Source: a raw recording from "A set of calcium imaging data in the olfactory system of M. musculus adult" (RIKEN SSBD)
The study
The dataset is in vivo two-photon GCaMP imaging at several stages of the adult mouse olfactory system: sensory neuron cell bodies, their axon terminals in glomeruli, and mitral/tufted cells. It was collected to compare activity during nasal airflow (natural breathing, artificial sniffing or continuous flow) and during odors at several dilutions.

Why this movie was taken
It is one trial of a series pairing guaiacol 1:1000 or acetophenone 1:100 with periodic or continuous airflow; this one is guaiacol, periodic (one artificial sniff per 0.6 s). Odor, dilution and airflow are inferred, chiefly from file labels; the imaged structures, mitral/tufted dendrites in glomeruli, are also inferred. GCaMP brightens when calcium rises; the variant is not recorded. Both panels show the same 509 x 24 µm strip, 0.66 µm per pixel. Top: fluorescence in gray. Bottom: dF/F against the mean of 47-52 s (black no change; red, yellow, white increasing; blue, cyan decreasing). There are 207 frames, 0.106 s apart, each the mean of 3 scans, covering 47.0-68.8 s of a 76 s recording. Odor onset, about 54 s, is inferred, not recorded. The bottom panel is blurred (4 µm), the top lightly smoothed; motion and bleaching are uncorrected.

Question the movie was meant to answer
Does calcium signal along this strip change during guaiacol with periodic airflow, and if so where, when and in what direction?

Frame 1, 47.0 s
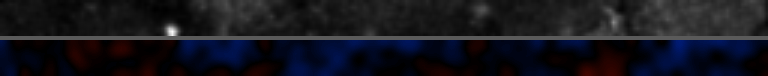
Mitral and tufted cells, the output neurons of the olfactory bulb, are probably what this strip crosses, where their apical dendrites branch into tufts inside glomeruli. In the mouse, each glomerulus gathers axons from sensory neurons expressing one odorant receptor. These axons release glutamate onto the tufts, while periglomerular and short-axon cells shape the response through inhibition. Depolarization and spiking let calcium into the dendrites and brighten GCaMP, so the signal follows activity with a lag set by calcium clearance and the sensor. Airflow alone can drive this pathway, since many sensory neurons are mechanosensitive, so each 0.6 s artificial sniff may pace the tufts even before guaiacol arrives. The trial asks which glomeruli the odor then excites or suppresses on top of that rhythm.

The network is now in its pre-odor state. Broad, finely textured areas of higher resting fluorescence fit dendritic neuropil, and the compact bright spot could be a cell body or a thick dendrite in cross-section. Resting brightness also reflects sensor expression, so it does not identify active cells. Weak, patchy departures from baseline in both directions show no glomerulus-sized response; sniff-linked activity, noise and slight motion cannot be separated in one frame.

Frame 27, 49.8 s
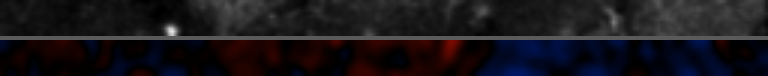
Airflow alone already paces the mitral and tufted tufts. Before odor, calcium rises and falls weakly about every 0.6 s along most of the strip, peaking near 47.2, 47.8, 48.4, 49.0 and 49.6 s, one cycle per artificial sniff. The near-global dip at 47.4 s is one trough between sniffs. Each swing is only about 5-10% and no stretch holds a lasting rise. Mechanosensitive sensory neurons probably supply this drive; in other mice, airflow excites about half of glomeruli (PMC13116878). Tissue movement explains little of it: the bright spot stays in place and its core shows no such rhythm, and the rhythm is absent before odor in a continuous-airflow trial of this strip.

The territories share the beat but not its strength or exact timing. The middle stretch follows some sniffs strongly (47.7 and 49.0 s) and nearly misses 48.4 s. The stretch just before the branched process stays raised at 49.1-49.4 s while its neighbours dip. Glomeruli with different receptors and inhibition would behave this way. A thin streak at 49.5-49.8 s, probably one dendrite, brightens with the middle stretch on one sniff.

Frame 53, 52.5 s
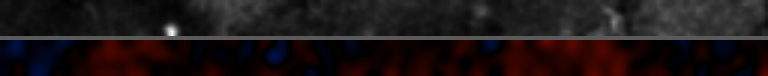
The tufts keep following airflow sniff by sniff, with no calcium rise that outlasts a cycle. The broad neuropil beyond the branched process shows it best: it peaks at 50.2, 50.7, 51.4, 52.0 and 52.6 s and falls below baseline between peaks. The 51.1 s dip is therefore an ordinary trough shared by most glomeruli, neither a lone focus shift nor a special episode of inhibition. The narrow dark gap beside the process, perhaps a glomerular border or vessel, joins in less.

The drive varies from sniff to sniff. The middle stretch answers strongly at 50.8 and 51.4 s but hardly at 50.2 and 52.0 s, while the neuropil beyond the process answers 50.2 s well and 52.0 s hardly at all. Shared airflow thus passes through glomerulus-specific gain, probably from receptor-dependent mechanosensitivity, local inhibition or noise. The thin streak of 49.8 s is gone by 50.2 s, so it was no lasting dendritic activation. By 52.5 s the next sniff is lifting most territories again, within this background.

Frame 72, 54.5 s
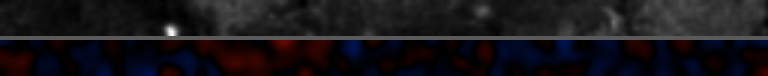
The tufts show no odor response yet, although guaiacol was probably switched on about half a second ago. Odor must still reach the epithelium, probably be drawn in by a sniff, and be transduced, so this silence says little about which glomeruli are sensitive.

Airflow-paced activity continues meanwhile. Most of the strip peaks near 52.6, 53.1, 53.8 and 54.4 s and dips near 52.9, 53.5 and 54.0 s, which fits the 0.6 s artificial sniff. Calcium reverses fully within each cycle, so clearance and GCaMP are fast enough here to follow single sniffs when the load is small. The neuropil just beyond the bright spot peaks slightly late, at 52.7 s, so it seems to oppose a dip that the other territories have already begun. On average before odor, the territory ending at the branched process leads and this neuropil trails by roughly 0.1 s. Such offsets are expected when glomeruli respond at different sniff phases. By 54.5 s the strip is falling from the last odor-free peak.

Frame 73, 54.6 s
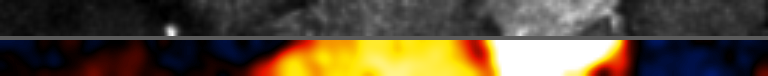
Guaiacol has most likely just reached the bulb: mitral and tufted dendrites in at least two neighbouring territories fill with calcium within one frame, about 0.1 s, far beyond any earlier fluctuation. The strongest territory, roughly 90 µm wide and ending at the branched process, exceeds the dF/F scale; the broader middle stretch rises less. A weaker seam divides them, as expected between glomeruli fed by different receptors. The middle stretch, roughly 135 µm, may hold one large glomerulus or more.

So abrupt a rise suggests a synchronized volley from sensory neurons, probably as one sniff carried odor to the epithelium. Tissue motion is an unlikely cause, since the bright spot stays put and both flanks remain near baseline. The broad neuropil past the process is only weakly negative, so inhibition there cannot be claimed. The dark gap beside the process responds much less, supporting a border or vessel.

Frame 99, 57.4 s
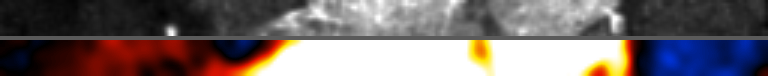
Guaiacol now drives mitral and tufted tufts in three territories, one volley per sniff. The middle one, slower at first, exceeds the dF/F scale by 54.7 s, and its fine dendrites stand out in raw fluorescence. Both central territories peak about every 0.6 s, near 54.9, 55.4, 56.0, 56.6 and 57.2 s, with partial drainage between, so sniffs renew the sensory drive.

A third, weaker territory lies just before the bright spot, about 55 µm wide. It jumps by roughly 43% at 54.7 s, then reaches only 22% on the second sniff and about 15-18% afterwards, almost emptying between sniffs. The central territories barely decline, so this adaptation marks a separate glomerular response and argues against scattered light; the neuropil between responds less.

The neuropil past the branched process sinks from about 54.9 s to roughly 11% below baseline and loses most of its airflow rhythm, so suppression of its ongoing drive is likely. In other bulb imaging, suppressed mitral and tufted calcium nearly always came with less glutamate input (PMC8059884), so reduced sensory input is at least as plausible as lateral inhibition. A small patch bordering the middle territory is also lowered.

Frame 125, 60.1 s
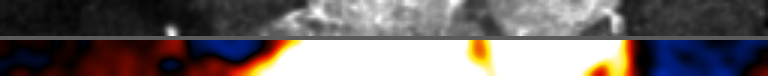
Guaiacol keeps exciting the mitral and tufted tufts in both central territories, with a fresh volley on every sniff. Raw fluorescence peaks near 57.8, 58.4, 59.0 and 59.6 s and drains to troughs near 57.6, 58.2, 58.8, 59.4 and 60.0 s; at 60.1 s both territories are filling again. Adaptation is slight: raw peaks fall only a few percent here and are about 9% below the first volley by 59.6 s. The troughs also tend to deepen, so each volley leaves less calcium behind.

The territory before the bright spot still answers every sniff, by roughly 14-19%, and returns to near baseline each time. Its initial adaptation has therefore levelled off.

The neuropil past the branched process stays below baseline, only slightly less deeply by 60.1 s, and its sniff rhythm remains faint. The large volleys nearby do not reach it, which excludes a focus shift as their cause and strengthens the case for suppression. The lowered patch beside the middle territory persists and reaches toward the bright spot, varying in extent without a steady expansion.

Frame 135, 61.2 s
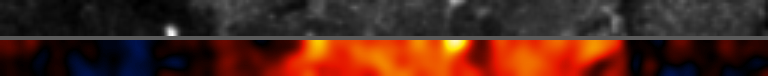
Mitral and tufted tufts in both central territories are losing their guaiacol drive. The last full volley peaks at 60.2 s; the next, expected near 60.8 s, never comes, and calcium falls smoothly past the usual trough level, though dF/F is still raised at 61.2 s. The territory before the bright spot misses its volley too, so odor delivery has probably ended, though its offset is not recorded. Clearance from the dendrites and GCaMP decay would explain the remaining tail. A small patch, probably a dendrite, at the middle territory's border with the seam decays more slowly.

The neuropil past the branched process stays below baseline through 60.8 s, then rises to about 11% above it at 60.9-61.1 s and returns near it at 61.2 s. This is the airflow rhythm coming back within one sniff of the missing volley. So fast a recovery supports odor-linked suppression and argues against bleaching; restored sensory input or released inhibition could both produce it. The peak is no higher than the largest pre-odor ones, so rebound excitation is not established. The lowered patch beside the middle territory recovers too.

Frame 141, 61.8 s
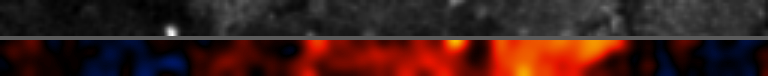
The territory ending at the branched process gets one more volley of excitation. Its mitral and tufted dendrites gain calcium from 61.3 s, peak at 61.4-61.5 s at roughly 107% above baseline and lose the increment by 61.8 s. The volley comes about 1.2 s, or two sniffs, after the last odor volley, so this glomerulus skipped one sniff and answered the next. The middle territory keeps draining, so the volley is glomerulus-specific and a focus shift is unlikely. Guaiacol lingering after delivery ends could still drive a more sensitive receptor population while falling below the other's threshold, although the skipped sniff fits simple waning poorly; an odor-off response or airflow acting on a freshly excitable glomerulus is also possible. Airflow before odor never evoked a comparable volley here.

The neuropil past the process swings with the sniff, from slightly below baseline at 61.3 s to about 11% above at 61.6 s, so this volley brings no sustained suppression. The territory before the bright spot, which guaiacol excited, stays near baseline. The seam-side patch still decays slowly.

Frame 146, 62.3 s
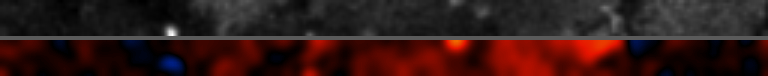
Guaiacol drive is now fading from the territory ending at the branched process. Its mitral and tufted dendrites pause in their decline, with a slight rise near 61.9 s, then lose calcium steadily through 62.3 s. This pause falls about one sniff after the 61.4-61.5 s volley, so a much weaker input probably still arrives; too little drive remains to recruit a full volley. The middle territory stays only weakly raised, while the seam-side dendrite still outlasts its surroundings.

The neuropil past the process goes from slightly below baseline at 61.9 s to about 17% above it at 62.1 s and is nearly back by 62.3 s. The neuropil beyond the bright spot rises at almost the same time. Both had peaked about 0.6 s earlier, so airflow is pacing them. The peak past the process is higher than any before odor, which suggests that airflow responses there have not only returned but are enhanced; a weak rebound from suppression is possible. The strong territory falls meanwhile, so a uniform brightness change cannot explain both.

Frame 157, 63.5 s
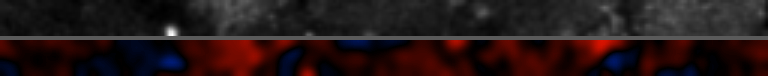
The guaiacol response is nearly over, and the glomeruli are back on the airflow rhythm. The territory ending at the branched process keeps losing calcium, with small steps up on each sniff (62.7 and 63.2 s); by 63.5 s its mitral and tufted dendrites are only weakly and patchily above baseline, most clearly beside the process. The middle territory is close to baseline and shows almost no sniff rhythm, although it had one before odor. Its seam-side dendrite, the slowest to clear, has nearly faded too.

The neuropil past the process and the neuropil beyond the bright spot brighten together at 62.7-62.8 s, fall back by 63.0-63.1 s, and rise again at 63.3-63.4 s. Peaks at 15-19% exceed nearly all those before odor, so airflow now excites these glomeruli more strongly. Increased sensitivity after suppression could explain the former, but the latter was not clearly suppressed as a whole. The contrast with the middle territory argues against movement, which should affect them alike, and suggests that odor leaves some glomeruli more responsive to airflow and others less.

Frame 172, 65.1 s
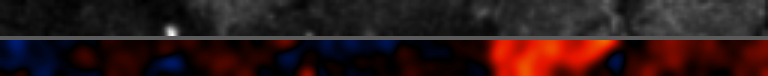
Airflow keeps driving the flanking glomeruli, while the territory ending at the branched process begins to respond more strongly. The neuropil past the process, suppressed during odor, peaks at 63.9, 64.6 and 65.1 s, one peak per sniff. The 64.6 s peak, about 24% above baseline and visible in raw fluorescence, is its largest so far; the fall by 64.8 s is the next trough.

The territory ending at the process rises on the same sniffs, by only small steps at 63.8 and 64.5 s and then to about 29% across its width at 65.1 s. The middle territory stays near baseline. The rise respects the territory's borders, as expected if mitral and tufted dendrites in one glomerulus are excited together.

The 65.1 s event is thus a stronger response within an ongoing sniff-paced series, not an isolated burst. Airflow is the likely trigger, and lingering guaiacol explains a recovery of drive this late poorly. External tufted cells, which burst intrinsically but are entrained by sensory input (PMC13116878), may amplify it. The large 64.6 s rise past the process could include delayed rebound.

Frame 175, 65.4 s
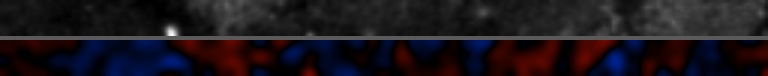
The territory ending at the branched process has fired only briefly on this sniff, and its mitral and tufted dendrites are now clearing the calcium. The signal falls step by step across the whole territory from 65.1 s, leaving only weak patches by 65.4 s, while the middle territory stays near baseline. This smooth decay within fixed borders fits calcium extrusion and unbinding from GCaMP after one synchronized event better than tissue movement. The event falls on the sniff beat, so airflow is its likely trigger, though an intrinsic burst entrained by the sniff could contribute.

Clearance takes about 0.3 s, much like the loss after the 61.4-61.5 s volley. The longer fade after guaiacol therefore probably also involved waning input, although a larger calcium load can clear more slowly.

The neuropil past the process slips from weakly raised to mixed around baseline, and the stretch before the bright spot dips. Both are the usual trough between sniffs, so neither establishes inhibition.

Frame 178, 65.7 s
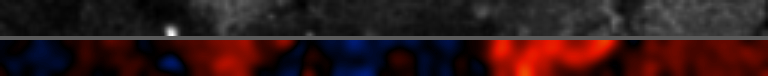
The territory ending at the branched process is excited again on the next sniff. Its mitral and tufted dendrites start gaining calcium at 65.5 s across nearly the whole width and reach about 23% above baseline at 65.7 s, somewhat less than at 65.1 s, while the middle territory stays near or slightly below baseline. The sharp edge facing the middle territory again marks one glomerulus being recruited together and argues against movement. The stepwise climb over about 0.3 s suggests less tightly synchronized input than at 65.1 s.

The interval of about 0.6 s continues the beat of the smaller rises at 63.8 and 64.5 s, so airflow pacing is now well supported. An intrinsic burst generator would have to be entrained to the sniff to keep this timing. Both recent responses exceed those at 63.8 and 64.5 s, which simply waning guaiacol does not predict.

The neuropil beyond the bright spot rises from 65.6 s and that past the process by 65.7 s, both modestly, as expected for a shared airflow drive.

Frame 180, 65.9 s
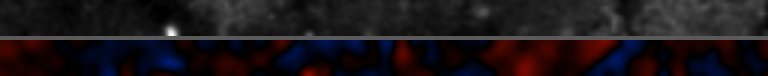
The latest volley in the territory ending at the branched process is over: its mitral and tufted dendrites reach their calcium peak at 65.7 s, lose much of the rise within one frame, and are only weakly raised by 65.9 s. Excitation therefore stopped at about the peak, so the climb was a short burst and not the start of sustained drive. The territory dims together, keeping its edge with the middle territory, which stays mixed around baseline.

This burst was slightly smaller than the 65.1 s one and fades in about 0.2 s, which again suggests that the slow fade after guaiacol included waning input. The neuropil past the process and that beyond the bright spot, still raised at 65.8 s, return to mixed levels by 65.9 s. Their shared timing fits the end of one airflow-driven input to several glomeruli; the same sequence has accompanied each recent sniff, which makes a chance movement unlikely.

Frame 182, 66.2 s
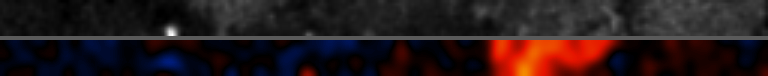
The territory ending at the branched process is recruited by another sniff, and more abruptly. Its mitral and tufted dendrites are only weakly raised through 66.0 s, then gain calcium across nearly the whole width by 66.2 s, already matching the 65.1 s peak. Filling within about 0.1 s, unlike the stepwise climb before 65.7 s, suggests more tightly synchronized excitation, most intense on the side nearer the middle territory.

The middle territory stays near baseline. The neuropil past the process is only faintly raised, and that beyond the bright spot is near baseline. They have not necessarily missed the sniff: before odor this territory led them by about 0.07-0.1 s, roughly one frame. Such a lead, and the fixed borders, argue against tissue movement.

Bursts spaced roughly 0.5-0.6 s apart continue the sniff beat. External tufted cells can burst intrinsically, but are entrained by sensory input in other work (PMC13116878), so they may amplify the airflow drive. Recovery to the 65.1 s level after a weaker sniff argues against simply waning guaiacol and suggests that glomerular excitability or input is not falling.

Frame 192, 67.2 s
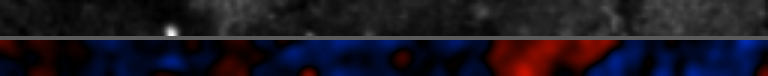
The territory ending at the branched process fires on two successive sniffs, each more strongly than the last. Its mitral and tufted dendrites reach about 45% above baseline at 66.3 s, lose most of that by 66.6 s, refill to about 54% at 66.9 s and are only weakly raised by 67.2 s. The peaks since 65.1 s are about 0.6 s apart, matching the sniff cycle, while the middle territory stays near or slightly below baseline. Residual calcium of about 10% at 66.6 s may add to the next peak but cannot explain its size, so growing input or excitability is likely.

The flanks join on the same beat, slightly later. The neuropil beyond the bright spot peaks at 66.4 s and again at 66.9-67.0 s; that past the process rises modestly at 66.3-66.4 s and more at 66.9-67.0 s, between dips at 66.7 and 67.2 s. Airflow-paced input to several glomeruli explains this better than intrinsic bursting confined to one, and the glomerulus-specific growth shows that the same sniff is read out with different gain.

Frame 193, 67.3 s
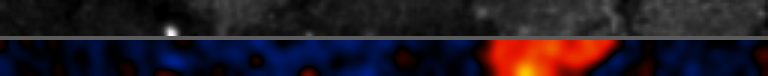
The territory ending at the branched process answers the next sniff. Its mitral and tufted dendrites still hold weak residual calcium at 67.2 s, about 11% above baseline, then refill across the whole width to about 34% by 67.3 s, with the strongest gain again on the side nearer the middle territory. Filling within about 0.1 s points to a synchronized volley, and leftover calcium can account for only part of it.

The middle territory and both flanks stay near or slightly below baseline, and the territory's borders hold, so movement cannot explain the burst. The quiet flanks do not exclude a shared airflow drive, because they have tended to follow this territory by up to about 0.1 s. A glomerulus with a shorter latency or greater sensitivity would be recruited earlier in the sniff.

Peaks since 65.1 s have come every 0.5-0.6 s, regular within the frame spacing and aligned with the sniff beat. That favours airflow pacing; intrinsic tufted bursting may shape the response but need not set its timing.

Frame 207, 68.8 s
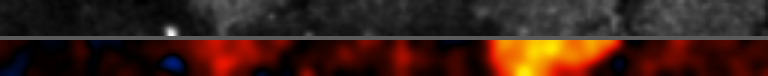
The territory ending at the branched process responds to every sniff, and each volley is larger than the one before. Its mitral and tufted dendrites peak at 67.4-67.5, 68.1 and 68.6 s, at roughly 64, 77 and 89% above baseline. The troughs between stay near 20%, so residual calcium adds little to the growth; stronger input or excitability is the likelier cause. Calcium is falling again at 68.8 s, still well above baseline. The sniff sets the timing: in a continuous-airflow trial of this strip the same territory rises only slowly to about 20% at this stage, with no 0.6 s rhythm. Intrinsic bursting alone is therefore unlikely to pace these volleys.

The middle territory, strongly excited by guaiacol, stays near baseline until a faint rise at 68.8 s, making renewed odor delivery unlikely.

Both flanks rise at 67.5 s, after being low at 67.3 s, which supports a short lag. Later the neuropil past the process follows weakly, while that beyond the bright spot is highest at 68.8 s as the bursting territory falls. That nearly strip-wide rise resembles earlier airflow peaks, though a slight focus shift could contribute.

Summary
Odorant-receptor-specific sensory axons excite mitral and tufted dendrites inside glomeruli, and local interneurons inhibit them. Before odor (47.0-54.5 s), airflow alone paced weak calcium swings of about 5-10% along most of the strip, one per 0.6 s sniff. At 54.6 s, about 0.6 s after the inferred odor onset, two central territories filled with calcium within about 0.1-0.2 s, then received a fresh volley on every sniff until 60.2 s, with raw peaks declining only about 10%. A third territory, just before the bright spot, jumped at 54.7 s and adapted to less than half. The neuropil past the branched process stayed about 11% below baseline, from 54.9 to 60.8 s, and lost most of its sniff rhythm.

Excitation collapsed when the volley expected near 60.8 s failed, probably as odor delivery ended. One territory, ending at the branched process, fired a further volley at 61.4-61.5 s, and the response had nearly faded by 63.5 s. Sniff-paced activity returned in the flanks by 61.0 s. From 65.1 s the same territory answered sniffs ever more strongly, reaching about 89% by 68.6 s. Airflow probably paces these volleys; why they grow is unknown.

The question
Yes for where, when and in what direction; the cause is partly inferred. Calcium rises strongly in two neighbouring territories from 54.6 s to about 60.3 s (57.4 s frame), far beyond the pre-odor sniff swings, and decays by about 63.5 s (62.3 s shows the tail). It rises more weakly, and adapts, in a third territory just before the bright spot (peak at 54.7 s). It falls modestly in the neuropil past the branched process, with recovery at 60.9 s, so suppression is likely. The patch beside the middle territory also dips. The bright spot itself changes little.

Guaiacol is the likely cause, and a second guaiacol trial repeats the pattern, but odor identity and timing are inferred and there is no air-only trial. The pre-odor rhythm is absent in a continuous-airflow trial, which supports airflow as its source. dF/F exceeds its scale, but raw fluorescence shows only slight adaptation in the central territories.

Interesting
1. One previously excited territory responds to sniffs increasingly from 65.1 s (68.8 s frame), while the other stays near baseline. The same growth appears in a second guaiacol trial, but not after acetophenone, which also excites this territory, and continuous airflow gives only a slow, unpaced rise. So sniffs set the timing and guaiacol probably leaves a glomerulus-specific after-effect; its mechanism is a guess. Stop or retime sniffs after odor, and image sensory terminals to see whether input grows.

2. The neuropil past the process loses both calcium and sniff rhythm during odor, then responds to airflow more than before for several seconds. Reduced sensory input is favoured by other work, where suppressed mitral and tufted calcium nearly always came with reduced glutamate (PMC8059884); lateral inhibition remains possible. Suppression is likely; mechanism is a guess. Image glutamate and dendritic calcium together, vary concentration, and block GABA receptors.

3. The 61.4-61.5 s volley recruits only one territory, after a skipped sniff, as the other drains. Its receptor may detect lower residual guaiacol, or it may be an off-response. Selectivity is well supported; the explanation is tentative. Measure odor with a photoionization detector and compare dilution thresholds and repeats.

